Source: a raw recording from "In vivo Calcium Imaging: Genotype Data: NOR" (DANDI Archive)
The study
Male mice of an HIV-1 Tat transgenic line, a model of how this viral protein affects the brain, are imaged with a head-mounted one-photon miniscope. Neuronal calcium activity is compared between Tat(+) mice and Tat(-) controls, without drug treatment, in novel object recognition (NOR) sessions.

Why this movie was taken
It is one recording of that collection, from a Tat(+) male (Animal#6, 99 days old), about 6 min into the session. The excerpt was not chosen for its content and may be uneventful. Left: fluorescence, fixed contrast. Right: the same field as dF/F with diffuse background removed, from each pixel's 35th percentile in this clip (black) to +3.1% (white); a neuron shows as a bright spot when its calcium rises, but vessel and lens edges can flicker with movement. Clip 0 to 59.64 s, 200 frames, about 0.3 s apart; each averages three raw frames (10.01 Hz), so faster changes are blurred. Pixels are binned 3x3 and rigid motion is corrected; bleaching is not. Brain region, indicator, scale and object-contact times are not given; the view may be rotated or mirrored.

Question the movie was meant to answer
Where and when do calcium signals change in this field during the minute, and are any changes local or field-wide?

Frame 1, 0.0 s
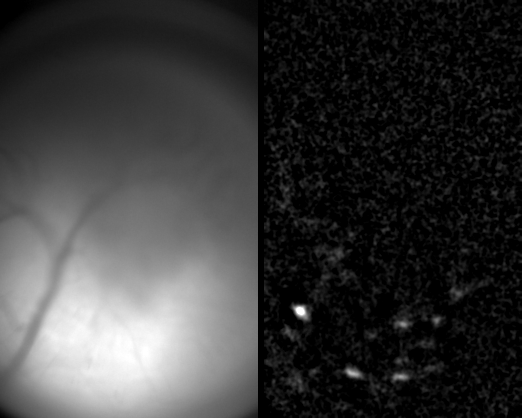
The system is a population of neurons in the brain of a behaving Tat(+) mouse, each carrying a calcium indicator. When such a neuron fires, voltage-gated channels and, at active synapses, NMDA receptors let calcium in; the indicator brightens within a fraction of a second, then fades over a second or so as pumps and exchangers clear the calcium. A spot therefore reports a recent burst of spikes, not single spikes. In other work, Tat protein, released by glia in these models, potentiates NMDA receptors and disturbs neuronal calcium, so the study asks whether activity during object exploration is altered; one animal without its control cannot answer that.

At this moment activity is sparse and local. One neuron beside the large branching vessel, which is dark because haemoglobin absorbs the light, has strongly raised calcium, and about four weaker, cell-sized spots lie scattered through the brightly fluorescent tissue on the vessel's other side. Since this is the first frame, their calcium may have risen before the clip began. The spot by the vessel is compact rather than drawn along its wall, which favours a cell over movement. The dim remainder of the field shows only noise, perhaps because indicator or focus is poor there, so its silence says little about its neurons.

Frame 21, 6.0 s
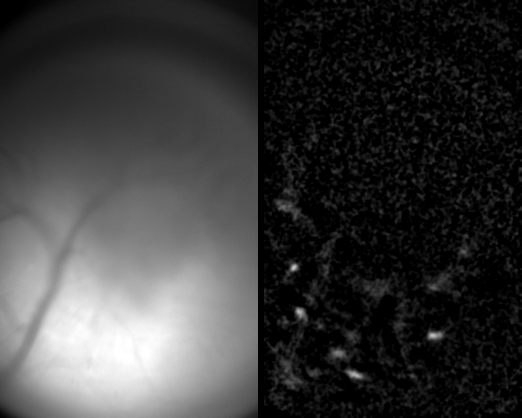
The active set of neurons is turning over cell by cell rather than rising or falling together. The neuron beside the large vessel starts about 4% above its surroundings, is already declining in the first second, falls to about half by 3.6 s and is still raised at 6 s; the display clips it, so it only looks constant for 2 s. That outlasts the one-second clearance I gave earlier, so it probably kept firing at a falling rate, though a slow indicator could also stretch the decay. A lower neuron dims by 2.1 s, peaks near 3.6 s, and falls again, suggesting a second burst. Three other early cells fade at different times. One near the lower end of the vessel rises from the first frames, peaks near 1.5 s and remains weakly raised at 5-6 s.

By 6.0 s three new cells have risen, one on the vessel's far side, from little signal at 5.1 s. Their near-coincidence may reflect shared input, or chance. Total fluorescence also climbs by about 2% between 3.6 and 6 s across bright and dim tissue alike. Removing the diffuse background hides this shared change, which could be out-of-focus calcium, blood volume, focus or illumination. Faint streaks along the vessels are more likely blood absorption or movement than neuronal calcium.

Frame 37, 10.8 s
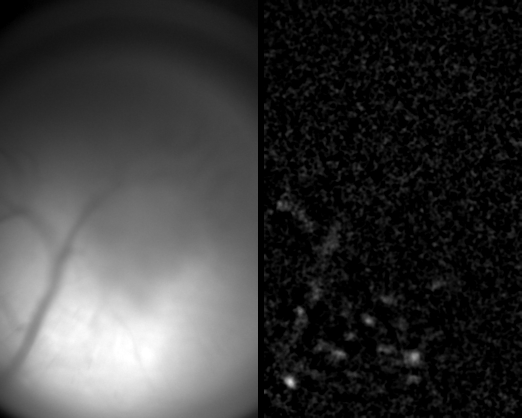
Activity keeps passing from cell to cell. Of the three cells that had risen by 6.0 s, the far-side neuron falls to about half by 6.9 s and then fires again, brightening at 7.8-8.7 s before fading. The one farthest from the vessel halves by about 7.2 s, and the third, a lower neuron, climbs to a peak near 7.2 s and is still weakly raised at 10.8 s. The lower neuron active earlier declines to about half by 8.4 s. Since some cells halve within about a second, the slower declines, including that of the cell beside the vessel, more likely reflect continued firing than slow indicator kinetics alone, although some GCaMP6s preparations need nearly 2 s to halve (PMC4177405) and the indicator here is not named.

The cell by the vessel's lower end rises again at 8.4 s, is strongest around 9.3-9.9 s and then dims; its position matches the one active there earlier. Two weaker cells join by 9.3 s, and two more, farther into the bright tissue, by 10.8 s. Such staggered timing argues against one drive controlling these cells.

The vessel brightens across its full width at 7.5 s and has largely faded by 8.4 s, suggesting a change in blood absorption or focus rather than neuronal calcium. Total fluorescence stays about 1% above its usual level until 10 s and then eases, a shared change separate from the single cells.

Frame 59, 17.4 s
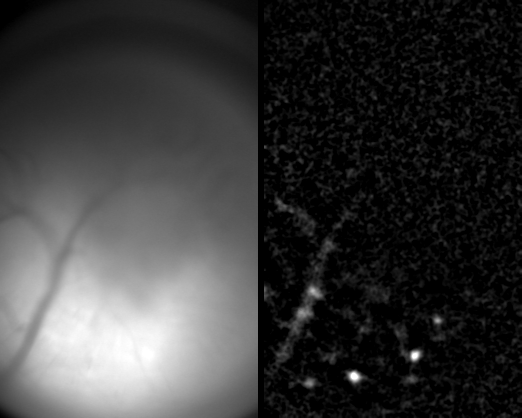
The population passes through a brief lull and then several of the same neurons become active again. Two neurons in the bright tissue peak at 11.4-12.0 s while the cell at the vessel's lower end stays raised. By 12.9 s all three are fading, and a neuron farther from the vessel has risen, only to lose most of its signal by 14.1 s. The lull is not complete: a far-side cell is moderately raised from 14.1 to about 15 s, and a lower neuron has a short burst near 14.4 s.

That lower neuron dims and then rises strongly by 16.2 s and more by 17.1-17.4 s, probably as its firing increases. By 17.4 s two earlier cells, including the far one, have also returned. Such reuse suggests recurring input to particular neurons, though shared timing in three cells could be chance. Total fluorescence across the field also sinks to its low point at about 15.3-16.2 s and recovers by about 1% or more by 17.4 s, so part of the common timing could be a shared background change.

The large vessel fades, then brightens across its full width by 17.4 s, while a thin vessel is most visible during the lull. Blood absorption or focus fits a whole-width change better than a sideways shift. Two brighter knots on the large vessel, one close to the neuron that was bright at the start, may be cells but remain ambiguous.

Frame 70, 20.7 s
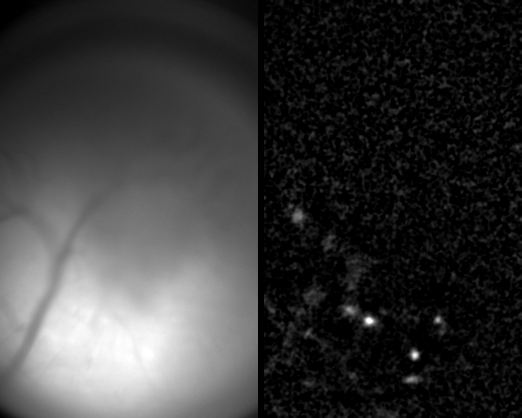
The cells active at 17.4 s separate in time, and activity shifts to a new pair, so their shared onset did not become a sustained population event. Of the two strongest neurons, the one nearer the vessel falls to less than half by 19.2 s, as expected if its firing stopped and its calcium was being cleared. The other peaks near 18.6 s, about 3.5% above its surroundings, and declines slowly to about 2.3% at 20.7 s, so it probably kept firing. The far neuron is weak at 18.0-18.6 s, brightens sharply by 19.2-19.5 s, then falls to about half by 20.7 s, suggesting a separate burst.

Two adjacent cells between these and the vessel emerge at 18.3-18.6 s. The compact one climbs to about 20.4 s; its blurrier neighbour, possibly deeper, rises to about 20 s and levels off. They may share input, or light scattered between them.

Of the knots on the large vessel, the upper one keeps brightening to 19.2 s, after the vessel streak has started to fade, and then weakens. That favours an out-of-focus cell there over a pure vessel effect, while the lower knot fades with the streak and remains ambiguous.

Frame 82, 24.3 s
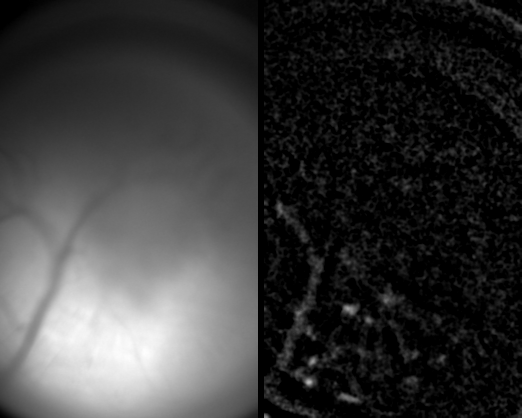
Activity moves back toward the vessel while the earlier cells decay at different rates. The neuron across the thin vessel keeps declining and has about half its 20.7 s signal by 22 s, probably as its firing ends. The compact cell of the adjacent pair fades gradually to 24.3 s. Its blurrier neighbour holds nearly steady and outlasts it, so that signal is its own rather than scattered light. The far neuron falls to a low level by 22.5 s, then briefly returns at 23.1 s.

Near the vessel's lower end, a cell rises from 21.3 s, is strongest at 22.2-23.1 s, then fades as one just below it emerges by 23.4-23.7 s and is still climbing at 24.3 s. This could be sequential input, or chance.

At 24.3 s the large vessel, a thin vessel and the lens rim brighten together. The rim contains no neurons and is displaced in that frame, so movement is likelier than a field-wide calcium event or blood absorption alone, and it could distort cell brightness in this frame.

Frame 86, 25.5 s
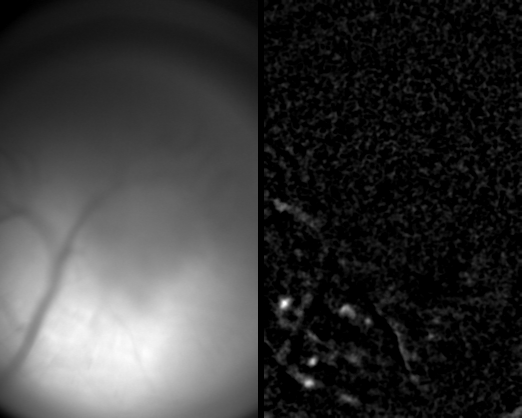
A neuron on the large vessel's far side begins a new burst while several already active cells keep their calcium raised. It is faint at 24.6 s, clear at 24.9 s and climbs to become the brightest cell by 25.5 s. Such a rise over about 1 s fits calcium entering faster than it is cleared during a run of spikes. It lies well away from the far-side cell active near 6 s, but at the site that was moderately raised near 14 s, so it is probably that site being reused. The two cells at the vessel's lower end stay raised together, the upper one dipping and then reviving by 25.5 s, so the apparent hand-over I described became overlapping activity. The blurrier cell of the adjacent pair also persists but turns arc-shaped, perhaps because two overlapping cells contribute unequally; its compact neighbour remains weakly raised.

The rim flash ends by 24.6 s while these cells persist, so their signals are not products of that moment. A small displacement nevertheless remains, and the large vessel mostly fades as one edge of the thin vessel stays bright, favouring residual movement over neuronal calcium there. Total fluorescence falls by about 2% over bright and dim tissue during these seconds while the far-side cell rises, so the local burst and the shared change are separate.

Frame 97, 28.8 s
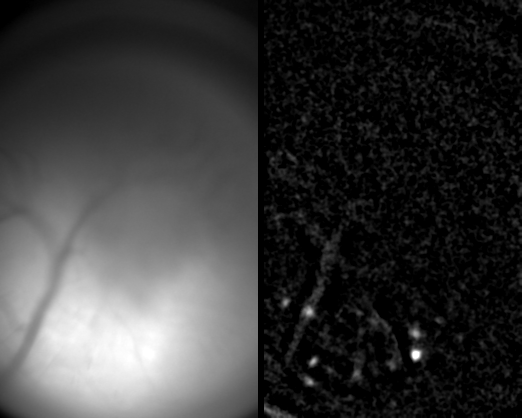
Activity now shifts to neurons around and beyond the thin vessel, while cells near the large vessel quieten. A neuron beside the thin vessel appears by 26.7 s, is the strongest cell by 27.0 s and stays bright to 28.8 s, even standing out in the unprocessed fluorescence. It rises more than 3% above its surroundings and probably fires a sustained run of spikes, though the display saturates and hides its exact peak. The far neuron starts slightly earlier, at about 26.4 s, peaks near 27.3 s and has mostly gone by 28.8 s, as a third cell, close to the bright one, builds from 27.9 s. A weaker cell on the thin vessel's near side is raised from 27.0 to about 28.5 s. Near-coincident onsets with separate endings suggest common input at most, not lasting synchrony.

The far-side neuron is down to about 60% by 27.0 s and then lingers weakly, and the arc-shaped cell loses half its signal by about 26.1 s. The two at the large vessel's lower end reach fresh peaks at about 26.4 and 27.0 s before declining, consistent with renewed and then waning firing.

The large vessel brightens across its width at 28.2 s, again probably from movement or blood absorption, and the tissue shifts slightly by 28.8 s. A spot on the vessel is present from 26.7 s, before that streak, and is compact by 28.8 s, which leaves a neuron there possible. Total fluorescence recovers by about 2% over the same interval.

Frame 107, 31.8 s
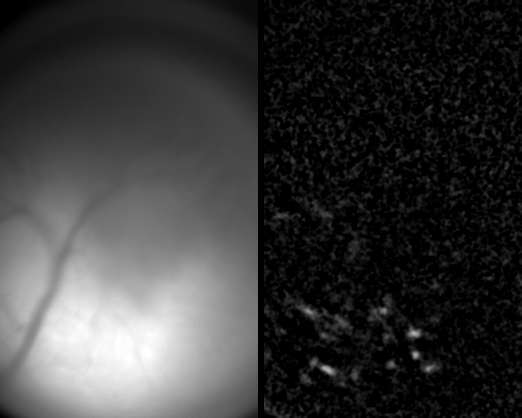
Activity passes through a staggered series of neurons between the thin vessel and the lower end of the large one. A cell beside the thin vessel peaks near 30.0 s; its neighbour, weakly active shortly before, is strongest at 30.6 s. The lower neuron that burst in the first 20 s is active again around 30.9 s, and an elongated fourth cell is still brightening at 31.8 s as the earlier ones fade. Each probably fires a brief burst. The order might reflect sequential input, but one overlapping run could be chance.

The strongest earlier neuron, beyond the thin vessel, declines gradually yet stays raised, so its firing probably tapers off. Its upper neighbour falls to less than half by 30.6-31.2 s and returns by 31.8 s, when a new cell also appears below the pair and a small spot by the upper thin vessel brightens, again showing independent timing.

The large-vessel streak is gone by 30.3 s, and the compact spot there has been replaced by an oblique band crossing the vessel. This weakens my reading of a single neuron: overlapping cells, a process or movement could explain it, since the tissue settled into a slightly displaced position just before.

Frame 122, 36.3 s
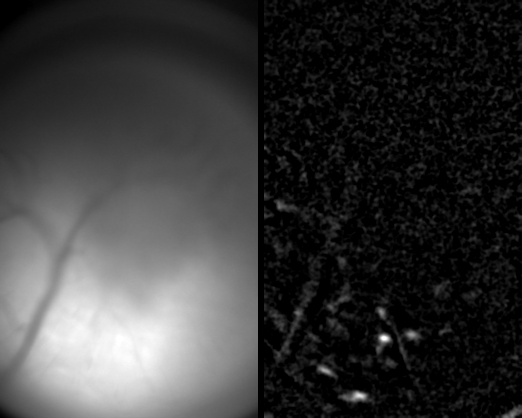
Activity concentrates into a few strongly firing neurons, each on its own schedule. Beyond the thin vessel, the upper neighbour that had just returned climbs to a strong peak by 33.0-33.3 s, then declines through 36.3 s. The previously dominant neuron below it keeps fading, and the newest cell of that group is nearly gone by 33.3 s, so neighbours in the same patch do not share one drive.

At the lower edge of the bright tissue, a neuron emerges from about 32.4 s and is strong from 34.2 s. Another, on the near side of the thin vessel, emerges at 33.6 s and peaks around 35.1-35.7 s. The elongated cell nearer the large vessel dims until 33.6 s, then strengthens again to 35.4 s, probably as its firing resumes. These three climb together between 33.6 and 34.8 s, perhaps through shared input, though the lower-edge cell started earlier.

At 36.3 s vessel edges and part of the lens rim brighten together, indicating movement. The elongated cell loses about half its remaining signal in that frame, having started to fall just before, whereas the other two dim only slightly, so part of the sharp drop may not be physiological. The oblique band has gone without resolving into a cell.

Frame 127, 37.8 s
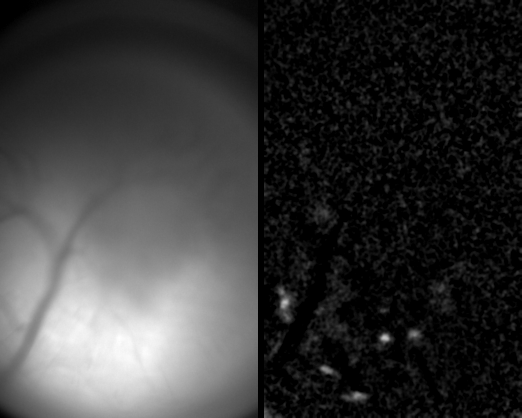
A neuron, or a tight cluster, on the large vessel's far side starts a burst while the cells active before it slowly quieten. It is faint at 36.9 s, clear at 37.2 s and peaks near 37.5 s, and its calcium stays raised at 37.8 s. Its position matches the far-side burst near 25.5 s, so this site is probably being recruited again. By then the signal is elongated and knotted, running obliquely to the vessel rather than along its wall. It also persists as the vessel streak, thin-vessel line and rim flicker disappear, so calcium is likelier than movement. The knots could be adjacent cells or one cell with a process.

The neuron on the thin vessel's near side, the elongated cell and the one at the lower edge remain raised but do not recover their former level as the movement settles, so their dimming at 36.3 s was probably at least partly waning firing. The cell across the thin vessel roughly holds its level, while the small spot above the pair becomes very faint.

The single-cell changes remain local, but total fluorescence drops by nearly 2% over bright and dim tissue and the large vessel turns darker than usual across its width. A rise in blood absorption or a focus shift could do this; less out-of-focus calcium is also possible.

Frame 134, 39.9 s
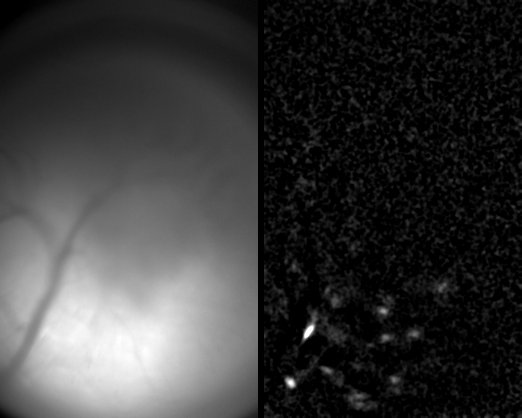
Two neurons beside the large vessel begin strong bursts as the far-side cluster falls silent. The cell against the vessel's near wall is faint at 39.0 s, clear by 39.3 s and the brightest in the field by 39.9 s; the one at the vessel's lower end is already visible by 38.7-39.0 s and climbs with it. Each probably fires a run of spikes that loads calcium faster than it is cleared, and the close onsets may reflect shared input or chance. The upper cell is drawn out along the wall, where movement could mislead, but its steady climb while the rest of the wall stays dark favours a neuron, perhaps partly shadowed by the vessel.

The far-side cluster fades over about 2 s, and the elongated cell, lower-edge neuron and cell on the thin vessel's near side also weaken, consistent with waning firing. The small spot above the pair recovers, strengthening to 39.9 s, so the cellular changes are local and mixed in direction. Total fluorescence, by contrast, is at a low point near 38.4 s and rises again everywhere by more than 1% by 39.6 s, a shared change whose source cannot be read from this movie. A diffuse glow near the vessel around 38.4-39.3 s may be out-of-focus cells or neuropil.

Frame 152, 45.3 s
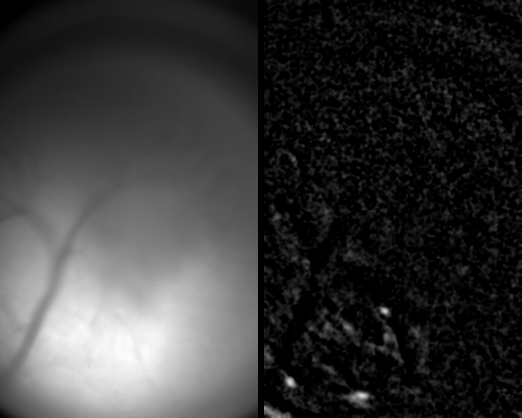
Three neurons hold their calcium high for several seconds while most of the others quieten, so activity narrows to a few persistent cells. The neuron at the large vessel's lower end stays bright to about 43.5 s, then weakens. The small spot above the pair strengthens sharply by 40.8 s and stays strong to 43.5 s. A cell at the lower edge of the bright tissue sharpens out of a diffuse patch by 41.7 s and is brightest around 42.6-43.5 s. Repeated firing probably keeps reloading calcium in each, and their overlap does not require shared input, since their onsets differ.

The cell against the near wall declines from 39.9 s and is almost gone by 43.5 s. It keeps its place and shape as it fades, which supports a neuron over movement. A blurrier cell nearby peaks around 41.7 s, then fades.

At 45.3 s thin-vessel lines, vessel edges and the rim brighten together, so movement or focus may exaggerate the final dimming of the persistent cells, although some dimming had begun by 44.4 s.

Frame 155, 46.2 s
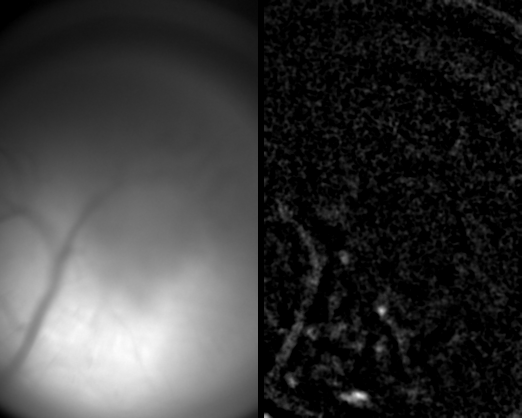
The three persistent neurons now separate, as their firing probably winds down at different rates. The cell at the large vessel's lower end loses calcium and is less than half as bright at 46.2 s as at 45.3 s, and the small spot above the pair dims by a quarter or more. Neither rebounds when the vessel and rim signals briefly clear at 45.9 s, so at least part of that dimming was probably real, although the last step coincides with new movement. The lower-edge neuron instead dips at 45.6 s and strengthens slightly again by 46.2 s, through renewed firing or because the movement had lowered its signal; its elongated shape perhaps reflects two overlapping cells.

The large vessel is dark at 45.3-45.6 s but brightens along its length at 46.2 s, together with the rim. This reversal within a fraction of a second suggests movement or a focus shift rather than neuronal calcium, and is probably too fast for blood volume alone. A compact spot near the vessel's branch point appears in that same frame. It could be a neuron starting to fire, but it needs to outlast the disturbance. No field-wide calcium event is evident among the cells.

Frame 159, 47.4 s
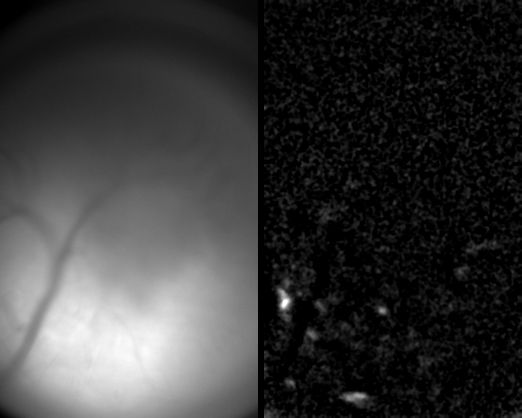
A neuron, or tight cluster, on the large vessel's far side starts a new burst while the persistent cells go on winding down. It is just detectable at 46.5 s, clear by 46.8 s, and climbs to the brightest signal in the field by 47.4 s, as expected when a run of spikes brings in calcium faster than it is cleared. Its rise begins during the movement but continues after the vessel streak and rim flicker subside at 47.1 s, so movement is an unlikely cause. Its position matches the cluster active near 37.5 s, so the same site has probably been recruited again, and its uneven, elongated shape still allows more than one cell.

The spot near the branch point fades with the disturbance and is gone by 47.4 s, so it was probably movement rather than a neuron starting to fire. The small spot above the pair and the lower-edge neuron end dimmer but stay raised, consistent with waning firing. A cell on the vessel's near side remains weakly active, clearest around 46.5-47.1 s. These cellular changes are local and run against a total fluorescence that is falling across the field, by about 1% in the bright tissue since 45.9 s.

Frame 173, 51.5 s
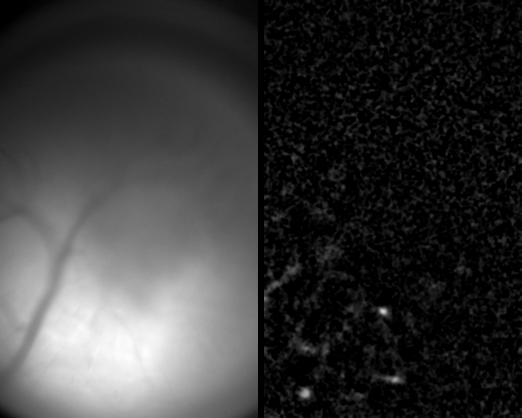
Activity dips and then restarts in a different set of neurons. The far-side cluster peaks at 47.7-48.0 s, falls to about two-thirds by 48.9 s and a third to two-fifths by 50 s, and is nearly gone by 51.5 s, as its calcium is probably cleared after firing slows. The lower-edge neuron also declines, and a small cell just above it, at the site of the lower neuron of the first 20 s, is weakly active only from about 48.9 to 50.0 s, leaving few strong cells by then. Total fluorescence reaches its lowest level of the clip near 48.3 s, about 3% below usual in the bright tissue, and climbs back by about 2% by 51.5 s. The dip is therefore partly shared across the field, but blood volume, focus or out-of-focus calcium could all produce the shared part.

The small spot above the pair dims until 49.8 s, then climbs to its brightest of this interval at 51.5 s, a likely second burst. A compact neuron near the vessel's lower end, faint at 49.5 s, is clear by 50.9 s and strong at 51.5 s, while a cell near the thin vessel's lower part appears at 50.9 s and strengthens. Shared input could explain this overlap, as could chance.

The thin line below the small spot follows the thin vessel and fades before the spot recovers, so it is more likely movement than a dendrite. The oblique far-side streak is similarly ambiguous.

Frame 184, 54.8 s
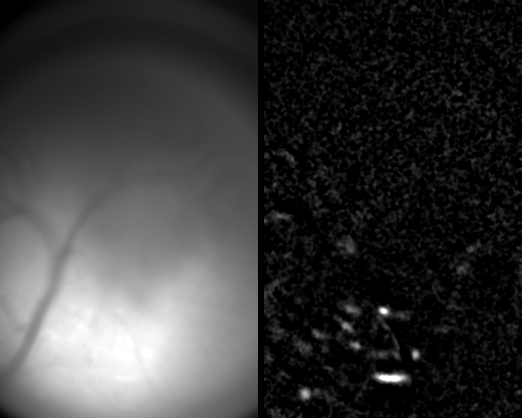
Activity becomes concentrated in four strongly active signals that start and stop on their own schedules. The neuron across the thin vessel appears at 51.8-52.1 s, stays near its maximum, about 3% above its surroundings, at 52.7-53.6 s, and has fallen to about two-thirds by 54.8 s, as expected if a run of spikes ends and calcium is being cleared. The cell near the thin vessel's lower part instead keeps strengthening and, by 54.8 s, stands out even in the unprocessed fluorescence, so it probably continues firing. Its bar shape could reflect merged neighbouring cells, or one cell stretched by lens aberration near the rim. The small spot above the pair stays strongly raised, while the neuron at the large vessel's lower end weakens after 53.3 s.

Several small spots emerge between the vessels from 53.6-54.2 s and persist to 54.8 s. They may be neurons starting to fire, but the thin vessel and large-vessel branches also become more visible at 54.8 s, so movement or focus could contribute. These changes are local. Total fluorescence meanwhile rises by about 2% between 51.5 and 53.3 s over bright and dim tissue, a shared change that cannot be assigned to neuronal calcium here.

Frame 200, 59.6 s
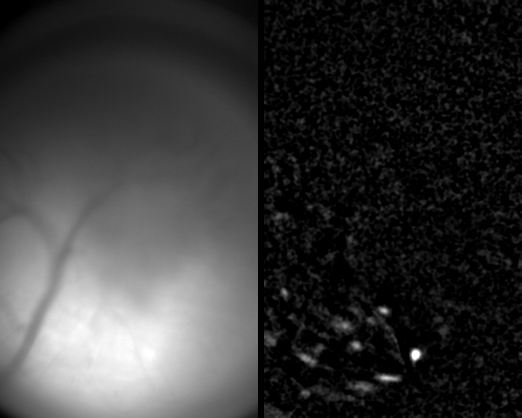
Activity passes from the bar-shaped signal to the neuron across the thin vessel, which fires a second strong burst. That neuron's calcium sinks to a low level by 57.2 s, then jumps within about 0.6 s to more than 3% above its surroundings and keeps rising to about 4% at 59.3-59.6 s, standing out even in the unprocessed fluorescence. The bar stays strong to 56.3 s, then declines to about half, probably as firing wanes; the small spot above the pair also weakens but remains active.

A far-side neuron emerges at 56.0-56.3 s, peaks near 57.5 s and fades; it lies next to the far-side site that burst before. The far neuron is clear at 57.2 s and nearly gone by 58.7 s, and a cell near the large vessel's lower end rises briefly around 57.2-57.8 s. Between the vessels, one cell strengthens to 55.7-56.3 s, while a lower one fades and returns by 58.7 s, supporting separate neuronal activity over a shared movement effect.

The thin vessel's line persists throughout. It lies along one edge of the vessel beside a dark band, so a small lasting sideways displacement fits better than brief movement or blood absorption. The clip ends with cellular calcium changes still local and staggered, while total fluorescence drifts by about 1-2% across the field for reasons the movie does not reveal.

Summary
Neurons in this field carry a calcium indicator. Firing lets calcium in and brightens a cell, and pumps and exchangers then clear the calcium. Over the minute, a few neurons at a time were active, and the active set kept changing. A cell beside the large vessel was strongly raised at 0 s, fell to half by about 3.6 s and was still raised at 6 s. Three cells brightened together by 17.4 s but separated by 20.7 s. A bright neuron across the thin vessel dominated around 27.0-28.8 s, and staggered neighbours followed until 31.8 s. One far-side site burst near 25.5, 37.5 and 47.7 s. Between the last two, three neurons stayed raised for several seconds (about 41-45 s), probably through repeated firing. Activity dipped near 50 s, restarted by 51.5 s, and ended with the neuron across the thin vessel strongly raised at 57.8-59.6 s. Rim flicker, notably at 24.3, 28.8, 36.3 and 45.3-46.8 s, reflected small movements. Separately, total fluorescence drifted over the whole field by about 5% from peak to trough.

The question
The movie answers this partly. Local changes are clear: cell-sized calcium signals rise and fall at different times throughout the minute, nearly all in the bright tissue around the large and thin vessels. Frames at 0.0, 20.7, 36.3, 46.2 and 59.6 s show different active sets, with some sites reused. There is also a field-wide change, which the background-removed view hides. Raw fluorescence rises by about 2% by 6 s, dips near 26 and 38 s, is lowest near 48 s (about 3% below usual in the bright tissue), and is high again near 53 s, almost in parallel in bright and dim tissue and in patches without active cells. It is as large as many single-cell signals. It is not the sum of the visible cells, and its cause is open: such backgrounds in microendoscope recordings can come from out-of-focus neurons or neuropil, blood flow and focus drift (PMC5871355). Tat(-) recordings of the same collection also show field-wide swings of a few percent. So no field-wide calcium event is demonstrated, but none can be excluded. Quiet, dim tissue is uninformative. Without object-contact times or a matched Tat(-) comparison, nothing here can be attributed to novelty or Tat.

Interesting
1. Some sites are reused: the position across the thin vessel is active near 11.4, 18.6, 27.6, 53 and 59.6 s, the far-side site near 25.5, 37.5 and 47.7 s, and the lower-edge one near 35 and 43 s. Recurring input, high excitability or behavioural tuning could explain this. I am fairly sure of the recurrence, not its cause. Extracted traces aligned to behaviour, across sessions and genotypes, would test it.

2. Signal durations differ: the far neuron loses half its signal within about 1.5 s of its 19.5 s peak, while three cells stay raised for seconds around 41-45 s. Firing patterns probably differ, but altered calcium clearance, perhaps influenced by Tat, is possible. My confidence in either cause is low to moderate. Event-decay fits and slice recordings with controlled spiking, in Tat(+) and Tat(-) mice, would separate them.

3. Nearby cells sometimes start together but stop separately, as at 17.4-20.7 and 26.4-28.8 s. Shared input with separate local control could do this, but so could chance or a shared background; my confidence is low. Comparing onset coincidence with time-shuffled traces in longer recordings, after correcting for scattered light, would test it. A second, calcium-independent excitation wavelength would show whether the field-wide drift is calcium or blood and focus.

